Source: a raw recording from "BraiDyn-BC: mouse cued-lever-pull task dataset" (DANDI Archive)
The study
Water-restricted, head-fixed mice learn over 15 sessions to pull a lever with the right forelimb within 1 s of a tone and hold it for water, during imaging of the whole dorsal cortex. The collection (25 mice) was made to relate cortex-wide activity to movement and learning.

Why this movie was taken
It is one routine excerpt, not chosen for its content, from training day 7: awake male VG1-GC#105 (VGluT1-Cre::Ai162, 133 days). GCaMP6s in excitatory neurons reports population calcium, not single cells, through intact skull. Olfactory bulbs top, visual cortex bottom, left hemisphere left. Left panel: blue-excited fluorescence, fixed contrast. Right: blue minus violet dF/F against each pixel's 25th percentile in the clip, -8.7% (black) to +36.9% (white); brighter = more active, some vessel signal remains. 199 frames, 0-59.4 s, about 0.3 s each (9 raw frames averaged), so fast events blur. Scale not recorded. Tones (0.2 s): 3.8, 40.8 s (successful pulls; water 4.4, 41.3 s), 9.5 s (pull too short), 51.8, 56.3 s (missed). Longer pull bouts: 4.0-6.3, 9.5-11.6, 20.0-23.9, 30.7-32.2, 34.9-37.1, 40.9-43.6 s. Licks include 4.1-6.3, 40.9-42.3, 58.0-59.0 s.

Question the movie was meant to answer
Does activity across the dorsal cortex change around tones, pulls, licks, water or other movement, and if so where and when?

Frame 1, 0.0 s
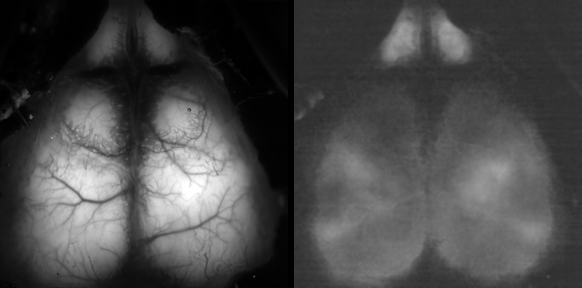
The dorsal cortex of an awake, head-fixed mouse is seen through intact skull, with the olfactory bulbs in front, frontal and motor cortex behind them, then somatosensory cortex, and visual and retrosplenial cortex at the back. Excitatory VGluT1 neurons carry GCaMP6s, so each patch reports summed calcium from many cell bodies, dendrites and axons. Cortical areas are linked by long-range axons, by the callosum between hemispheres and by loops through thalamus. In other work, movement and arousal engage much of this network, while licking and forelimb use add activity in sensory and motor areas. The clip tests how tones, right-forelimb pulls (controlled mainly by left motor cortex) and water change this pattern.

No tone has sounded yet, but a lever pull is recorded just as the clip opens (0.0 s), and the cortex is already active. Both bulbs stand about 17% above their own low baseline, probably reflecting sniffing-related mitral and tufted cell input. Parietal-somatosensory territory is active on both sides, more strongly on the right, and paired bands reach the posterolateral cortex. Frontal and motor cortex sits lower, only 3-5% above its baseline. This patchy, roughly bilateral pattern is probably the sensory and body-movement end of that pull rather than rest, although its start lies before the clip; slow GCaMP6s decay means some of it may outlast earlier events, and residual blood signal may contribute.

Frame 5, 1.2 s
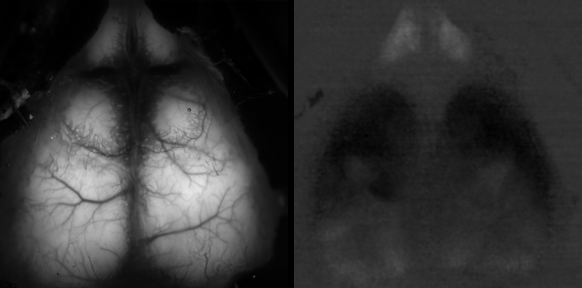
Excitatory activity is subsiding across both hemispheres in an orderly way, after the pull recorded at 0.0 s and well before any tone. Frontal and motor cortex fade first, from about 0.3 s, and sink below their low baseline by 0.9 s. The decline then extends along the lateral somatosensory margin. The central somatosensory patches outlast it, leaving only faint traces at 1.2 s, when posterior cortex is back at about baseline. The bulbs decline more gradually, from 17% above baseline to about 5% by 1.2 s, and are still active when cortex is not, so they appear to follow a partly separate drive, perhaps sniffing.

Neurons are probably firing less, while pumps clear calcium and GCaMP6s slowly releases it. Body movement in these first 2 s is about half the session average, so a winding-down of movement and arousal after the pull is plausible, with the bilateral symmetry coming from shared callosal and thalamic drive. The front-to-back order may reflect when each area quieted rather than a travelling wave. Delayed blood inflow after the earlier activity could deepen the frontal trough if violet correction is incomplete.

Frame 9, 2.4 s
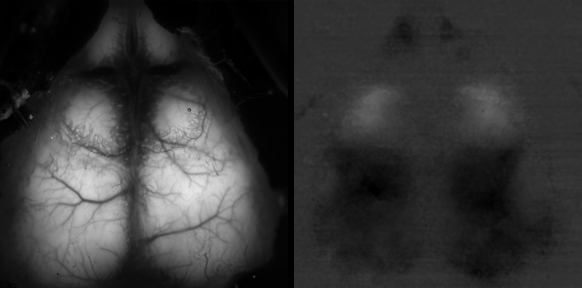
Frontal-motor neurons on both sides end the quiet period with a burst, while most cortex behind them stays suppressed. The trough first deepens until 1.8 s and spreads into posterior cortex. By 2.1 s, within a single frame, both frontal fields swing from about 7% below baseline to 10-11% above it, with a weaker rise in lateral somatosensory cortex, stronger on the right. By 2.4 s the lateral patches have faded and the frontal fields are slightly weaker. The bulbs reach baseline by 1.8 s and dip just below it by 2.4 s.

So fast a rise fits calcium entry during synchronized firing better than slow blood flow, and the brain image does not shift with it. No tone, lick or lever pull accompanies it and body movement is well below average, so the burst is probably spontaneous, preparatory, or tied to a small orofacial or whisker movement the load sensor would miss. Its symmetry argues against right-forelimb drive alone; ongoing activity in the two hemispheres is largely bilateral even in mice holding still (PMC6510533). Residual blood signal may deepen the vessel-linked dark spot on the left.

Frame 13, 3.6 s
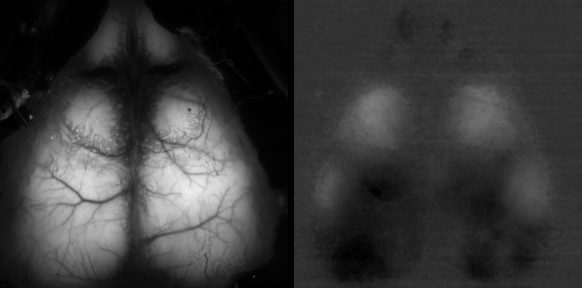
Frontal and motor neurons turn the brief burst into sustained activity on both sides, and lateral somatosensory cortex joins them before the tone. Both frontal fields are broader and stronger at 2.7 s than at 2.4 s, and stay high through 3.6 s. The lateral patches reappear at 2.7 s, weaken at 3.0 s, then stand out on both sides at 3.3-3.6 s, larger on the right. They are already present before the 3.8 s tone, so the tone did not start them.

Central parietal cortex recovers partly but remains low, while posterior, probably visual, cortex dips further, especially on the left by 3.6 s. The bulbs stay at or just below baseline. Body movement from 2 to 4 s is only about 0.3 of the session average, so this frontal-lateral pattern belongs to a nearly still body and does not need gross movement. Waiting for the cue, preparation, or small whisker and orofacial movements linking motor and somatosensory areas are plausible guesses; the symmetry is not specific to the right forelimb. The frontal fields wax and wane in alternate frames while the brain stays in place, so this may be a faster rhythm that 0.3 s frames undersample rather than separate bursts.

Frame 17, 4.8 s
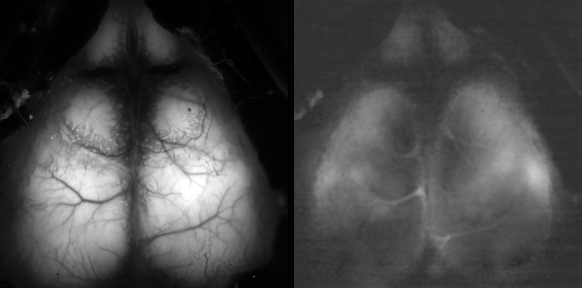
Frontal-motor and lateral somatosensory neurons strengthen activity already under way as the tone, pull and licking arrive. Both regions jump by 3.9 s, and by 4.2 s they join in a continuous lateral band on each side, while central and posterior cortex climb out of their trough. The recruitment is therefore broad, and body movement rises to nearly twice the session average in the same 2 s, so it probably combines movement commands, limb and mouth feedback, and arousal. Tone, pull and lick onsets (3.8-4.1 s) are too close to separate here. The lateral focus becomes stronger on the right (24% against 16% at 4.8 s), so left motor control of the right forelimb does not dominate; licking and orofacial input may contribute more.

Frontal activity peaks around 3.9-4.2 s and its medial part fades by 4.8 s, although pulling and licking continue, suggesting emphasis on movement initiation. The bulbs rise from 4.2 s and are clear at 4.5-4.8 s, around water delivery, perhaps through sniffing. Midline and draining vessels also brighten from 4.5 s, probably residual blood signal rather than neuronal firing.

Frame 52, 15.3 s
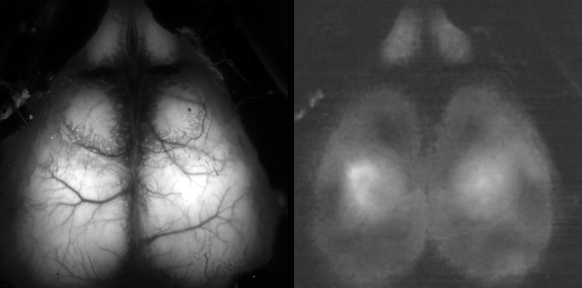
Excitatory cortex runs through repeated cycles of frontal recruitment, central takeover and widespread suppression. As the rewarded pull ends, frontal neurons fade and central parietal-somatosensory patches hold until 6.6 s; nearly the whole cortex then falls into a trough at 8.4-8.7 s. Frontal and lateral neurons break out of it at 9.0 s and reach about 23% above baseline by 9.3 s, before the 9.5 s tone and pull, so the tone did not start this recruitment; licking (9.4 s) may contribute.

During the pull, activity spreads and by 11.1 s concentrates in the central patches and posterior cortex, while lateral frontal cortex slips just below baseline by 11.7 s. Frontal neurons fire one brief burst at 12.3 s as the patches collapse, and by 12.9 s nearly all cortex is suppressed. Body movement drops from 1.5 to 0.3 of average here, so reduced sensory and motor drive could explain the trough.

Frontal and posterior cortex recover by 14.1 s. A pull with licking (14.4-14.9 s) then accompanies strong central patches that peak at 15.0 s, higher on the left (30% against 18%). This left bias fits right-forelimb feedback, though body movement is also above average. The bulbs rise alongside, perhaps with sniffing.

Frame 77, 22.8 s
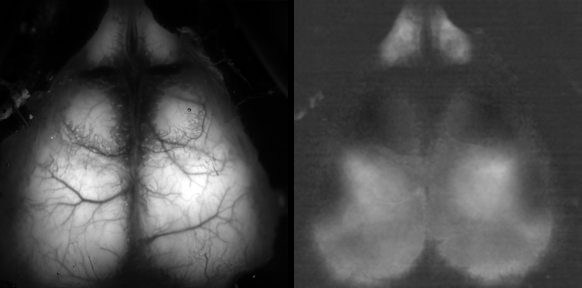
Excitatory activity passes from frontal to central and posterior cortex around a pull with no tone. The central patches of 15.3 s fade by 16.2 s, rebuild more weakly with posterior cortex around a short pull at 16.8 s, and collapse by 18.0 s. Anterolateral frontal neurons activate on both sides by 18.3 s, and at 18.9 s reach 16-18% above baseline, more than a second before the pull (20.0 s), while central and posterior cortex stays low. A lateral somatosensory focus joins at 18.9 s, clearer on the left. Body movement at 18-20 s is only 0.2 of average, so this is frontal activity in a still mouse, probably waiting or preparation; in self-initiated lever pulling, cortical activity also changes seconds before the movement (PMC9671502).

By 20.4 s activity spans both hemispheres with pulling and licking (20.1-20.7 s), probably mixing movement commands, sensory feedback and arousal. Frontal cortex then fades, its lateral part just below baseline by 22.5 s although the pull continues, while central parietal-somatosensory and posterior cortex stay active and body movement is well above average. This supports a frontal emphasis on preparation or initiation, with later feedback behind it, though the symmetry is not limb-specific.

The bulbs rise from about 20.7-21.0 s without water, so their earlier rise need not reflect delivery; sniffing remains a guess. Bright vessels suggest residual blood signal.

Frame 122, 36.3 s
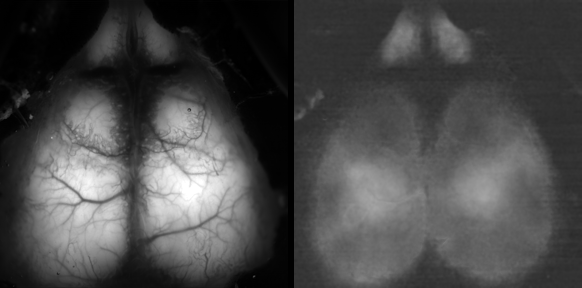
Excitatory cortex repeats the sequence of frontal lead, broad activation, central-posterior persistence and trough around further pulls without tone or water. After a trough at 24.9-25.2 s, central parietal and posterior neurons dominate from 26.1 to 27.6 s, with a pull (26.3-27.3 s) and the strongest body movement of the clip (2.3 times average). When movement stops (0.2 of average, 28-30 s), frontal neurons rise from 28.8 s to about 22% at 29.7 s, a second before the next pull and licking (30.7 s), again suggesting preparation.

Both hemispheres are broadly active by 31.5 s. Frontal neurons fade to baseline by 32.7 s, just after release, while central parietal-somatosensory and posterior cortex stay active; these then collapse, and nearly all cortex is suppressed by 33.9 s. Frontal-medial cortex recovers first, at 34.5 s, but only to about baseline. Activity spreads across both hemispheres by 35.1 s, just after the next pull begins (34.9 s), and concentrates centrally by 36.3 s as the bulbs rise.

This recurrence ties the pattern to movement rather than tone or reward, probably through limb and mouth feedback, body movement and arousal. No clear frontal activation precedes the 34.9 s pull, so a long frontal lead is not required. The trough probably combines reduced firing with residual blood signal; a vessel-linked left parietal spot stays darkest.

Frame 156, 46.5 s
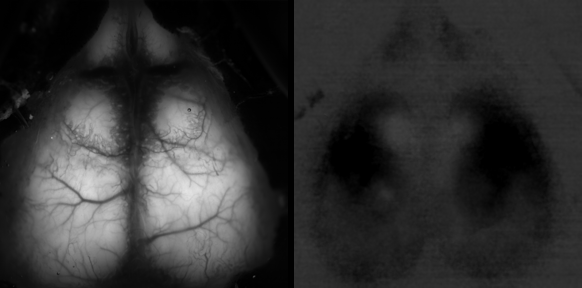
Excitatory cortex again leads with frontal activity, handles this rewarded pull with a lateral, lick-period pattern, then enters the deep trough seen after unrewarded pulls. After central activity to 37.5 s and a trough at 38.1-38.7 s, frontal neurons reach 12% above baseline at 39.0 s and stay active at 39.9-40.5 s, when compact lateral foci join. This precedes the 40.8 s tone in a still mouse (0.2 of average movement at 38-40 s), so the tone adds to activity already present.

At 41.7 s, with licking, pulling and fresh water, anterolateral frontal neurons, lateral somatosensory foci and central parietal patches are active on both sides, while posterior, probably visual, cortex is near baseline. The lateral foci weaken further after licking stops (42.3 s), so mouth and tongue input may drive part of them; the initially stronger left central patch could include right-limb feedback. The bulbs strengthen by 42.3 s, and posterior cortex rises by 44.1-44.7 s, after release. The right central patch brightens again at 44.7 s, so lingering GCaMP6s signal alone cannot explain it; body movement still slightly above average is a likely drive.

Frontal neurons fall below baseline by 45.3 s, before central and posterior cortex collapse by 45.9 s. At 46.5 s medial frontal cortex begins recovering while lateral sensorimotor cortex stays deeply suppressed. Water is therefore not needed for the trough, nor does it prevent it.

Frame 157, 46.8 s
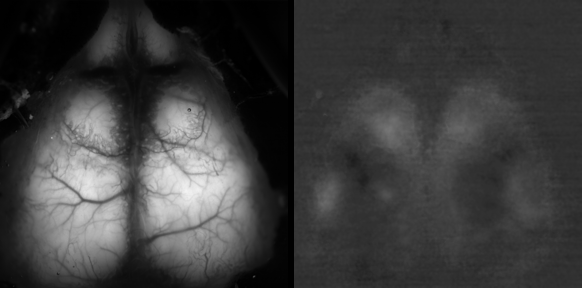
Frontal-motor neurons on both sides break out of the post-pull trough together, and lateral somatosensory cortex joins them within the same 0.3 s frame. The weak medial frontal recovery of 46.5 s becomes two broad active fields, 5-9% above baseline. Lateral somatosensory foci rise above baseline, compact and stronger on the left, more diffuse on the right. Central parietal cortex only climbs back toward baseline, staying lowest on the right, and the bulbs recover to about baseline without activating.

The pattern resembles the burst of 2.1 s, but here a pull and licking begin at about 47.0-47.1 s, at the end of this same averaged frame. The volley therefore probably belongs to the launch of that uncued movement, with medial frontal recovery starting slightly before it; its exact lead cannot be measured at this frame rate. Corticocortical, callosal and thalamic loops could help synchronize it. Such fast refilling of the deepest lateral trough argues against slow blood flow as its main cause. The left-stronger focus reverses the earlier right bias, so laterality is not fixed.

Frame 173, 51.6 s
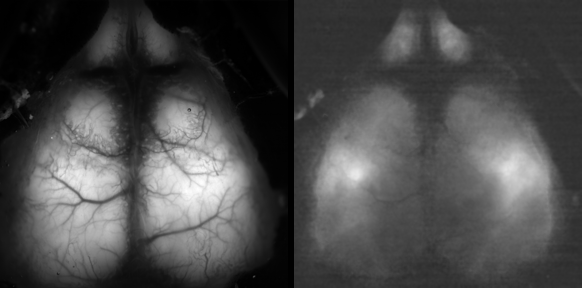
Excitatory activity moves from central to lateral sensory cortex and stays high for seconds after an uncued, unrewarded pull with licking (47.0-48.0 s). By 47.4-47.7 s paired central parietal-somatosensory patches have replaced the frontal burst, and they strengthen by 48.3-48.6 s while medial frontal cortex stays relatively low. From 49.2 s they fade as lateral somatosensory foci take over on both sides; by 51.6 s these are strongest, about 30% above baseline, and frontal neurons are broadly active again. The bulbs rise from about 47.4-48.0 s and stay active.

The central phase fits forelimb feedback and body movement during and just after the pull. The lateral phase comes as body movement falls from 1.1 to 0.4 of average, so it more likely reflects whisking or orofacial movement with sniffing than limb or trunk movement, relayed through thalamus and shared with motor cortex; whisker movement itself is not recorded. Renewed firing is needed to sustain it for seconds, with slow GCaMP6s decay prolonging the signal. Vessel outlines suggest some residual blood contribution.

The lateral foci precede the missed 51.8 s tone, so the tone did not start them; the mouse is unlikely to be quiescent, though perhaps otherwise engaged. The last averaged frame may just include the tone.

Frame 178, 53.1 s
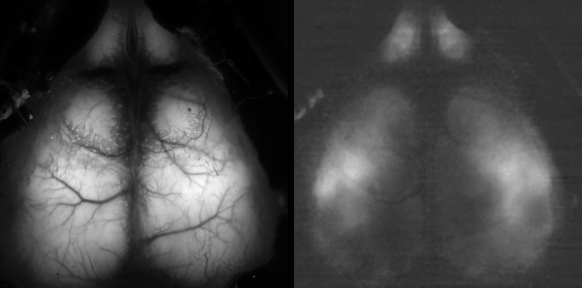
Excitatory cortex lets the 51.8 s tone pass without the broad frontal-motor surge seen at 3.9 s, and keeps its lateral sensory pattern instead. At 51.9 s a small focus appears at the left posterolateral margin, with a fainter one on the right, and posterior cortex lifts slightly. The left focus is only about 2% stronger than a frame earlier, weakens by 52.2 s and is nearly gone by 52.5 s. Its timing and place could fit a brief auditory cortex response, but local changes of this size also occur without tones, and one trial cannot exclude coincidence; whether the mouse heard the tone is not shown.

Frontal-motor neurons fade by 52.5 s and medial parietal cortex sinks toward baseline. The lateral somatosensory foci dip from 51.9 s to 52.2-52.5 s, then regrow by 52.8-53.1 s, spreading to the left lateral margin and backward on the right. This renewal implies fresh input rather than slow GCaMP6s decay alone, probably from whisker or orofacial movement, since body movement is below average. The bulbs stay active throughout, consistent with continued sniffing.

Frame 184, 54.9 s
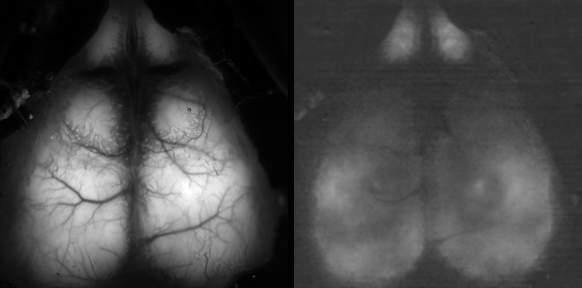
Excitatory cortex drops into a shallower, incomplete trough, then reactivates with emphasis on its posterior rather than frontal areas. The lateral somatosensory foci hold through 53.4 s and then fade. Frontal-motor neurons slip just below baseline by 54.0 s, and paired central parietal patches fall further, becoming the darkest sites. The lateral foci persist faintly and the bulbs lose only about a third of their signal, so this is not a uniform shutdown. Because no pull is listed here, troughs probably follow strong cortical activity more generally and need no preceding pull.

The lateral foci regrow by 54.6 s with a small right parietal focus, fainter on the left at 54.9 s, perhaps local limb or trunk input. By 54.9 s posterior, probably visual and retrosplenial, neurons rise by about 12% within one frame on both sides, while frontal cortex lifts only modestly. So quick a rise favours renewed firing. Rising arousal or the start of a small movement is a guess, since average body movement over 54-56 s is only 0.6 of normal; the next tone is over a second away and no licks are listed. Unlike 2.1 and 46.8 s, recovery need not start with a frontal burst.

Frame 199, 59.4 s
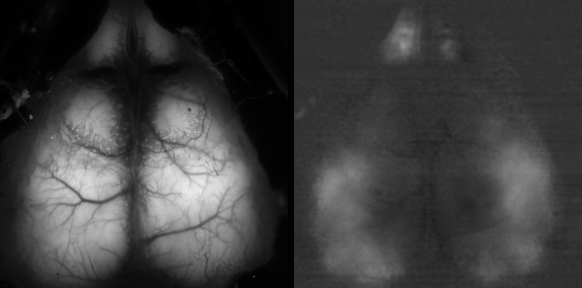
Excitatory neurons build the posterior-weighted reactivation into the strongest bilateral surge of the clip, without a pull or water. Lateral somatosensory and posterior cortex are already high by 55.8 s, so the 56.3 s tone did not start the surge. Posterolateral cortex, behind the lateral somatosensory foci, becomes the strongest site and approaches the top of the dF/F range by 56.4 s; it was climbing just as fast in the frame before, so an auditory response could be hidden there but is not separable. Frontal-motor neurons rise only modestly. Body movement at 56-58 s is 1.8 times average, so vigorous body movement with raised arousal, perhaps with whisking, is the likeliest accompaniment, although vessel outlines suggest some blood contribution.

Medial cortex fades first, from 57.6 s, and medial parietal cortex falls below baseline by 59.4 s, most deeply on the right, while lateral and posterolateral activity persists. Licking (58.0-59.0 s) accompanies this decline as body movement falls, so licking alone does not recruit broad cortex, though it may help sustain the lateral foci. The right bulb, stronger at 55.8 s, fades well below the left, so bulb drive need not stay symmetrical, perhaps because nostril airflow differs.

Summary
Excitatory networks in the two hemispheres moved together through recurring cycles of activation and quiescence, probably coupled by callosal, corticocortical and thalamic loops. A typical cycle began with frontal-motor neurons, often with lateral somatosensory foci, while the body was nearly still; broad recruitment accompanied pulling and licking; central parietal-somatosensory and posterior cortex then stayed active after frontal fading; and a trough followed. Frontal activity led at 2.1-3.6, 9.0-9.3, 18.3-19.8, 28.8-30.6 and 39.0-40.5 s. Deep troughs came at about 1.5-1.8, 8.4-9, 13, 33-34, 38 and 45-46.5 s, with and without reward. After an uncued pull with licking at 47-48 s the cortex stayed active for seconds, as activity passed from central to lateral somatosensory cortex (51.6 s). After a shallower trough at 54 s, the strongest surge, posterolateral and posterior, peaked near 56-57 s during strong body movement. Olfactory bulb activity followed a partly separate course. Slow GCaMP6s decay, 0.3 s averaging and residual blood signal limit precise timing.

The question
Yes for movement, only partly for the rest. Central parietal and retrosplenial activity follows body movement (correlation about 0.8 over thirty 2 s periods), while lateral frontal activity does not (about 0). The same mouse resting without tones or water shows the same split (0.9 or more against -0.2 to -0.3), so the central signal needs neither task nor reward. Both hemispheres are broadly active around pulls (3.9-4.2, 20.4, 31.5, 35.1 s), and central activity persists after frontal fading (32.7, 36.3 s). Frontal activation preceded most longer pulls, but no clear rise came before 34.9 s, and a frontal burst at 12.3 s had no pull for 2 s. It also preceded the 3.8, 9.5 and 40.8 s tones, so those tones did not start it. On rewarded trials tone, pull and lick overlap and cannot be separated. The missed 51.8 s tone brought no frontal surge, only a weak posterolateral focus. Licking at 41.7 s accompanied lateral foci, but at 58-59 s overall activity declined. No distinct water response emerged. The largest event, from 55.8 s, had no pull and began before the 56.3 s tone.

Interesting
1. Frontal-motor neurons are most active relative to central and posterior cortex when the body is quiet, often one to two seconds before a pull. This may be waiting or preparation; in self-initiated lever pulling, cortical activity also changes seconds before movement (PMC9671502). The timing is clear here, its meaning is not. Face and whisker video, and comparing quiet periods that do or do not end in a pull, would test it. Electrodes and unaveraged frames would also show whether the fastest bursts are abnormal synchronous discharges, reported in some GCaMP6 lines (PMC5604087).

2. A posterolateral focus, stronger on the left, appeared at 51.9 s after an ignored tone. It could be auditory cortex responding without engaging motor cortex, but it is only about 2%, and the average of 11 ignored tones in the same mouse on day 12 shows no matching focus. Confidence is low. Averaging many missed tones against matched silent periods and mapping the auditory cortex in this mouse would test it.

3. The right olfactory bulb rose above the left at 55.5-56.1 s, then faded well below it by 59.4 s, although the bulbs were otherwise similar. Unequal nostril airflow or central modulation could explain this. The asymmetry is clear, but its cause is not. Separate nostril airflow recordings, with brief one-sided occlusion, would test it.

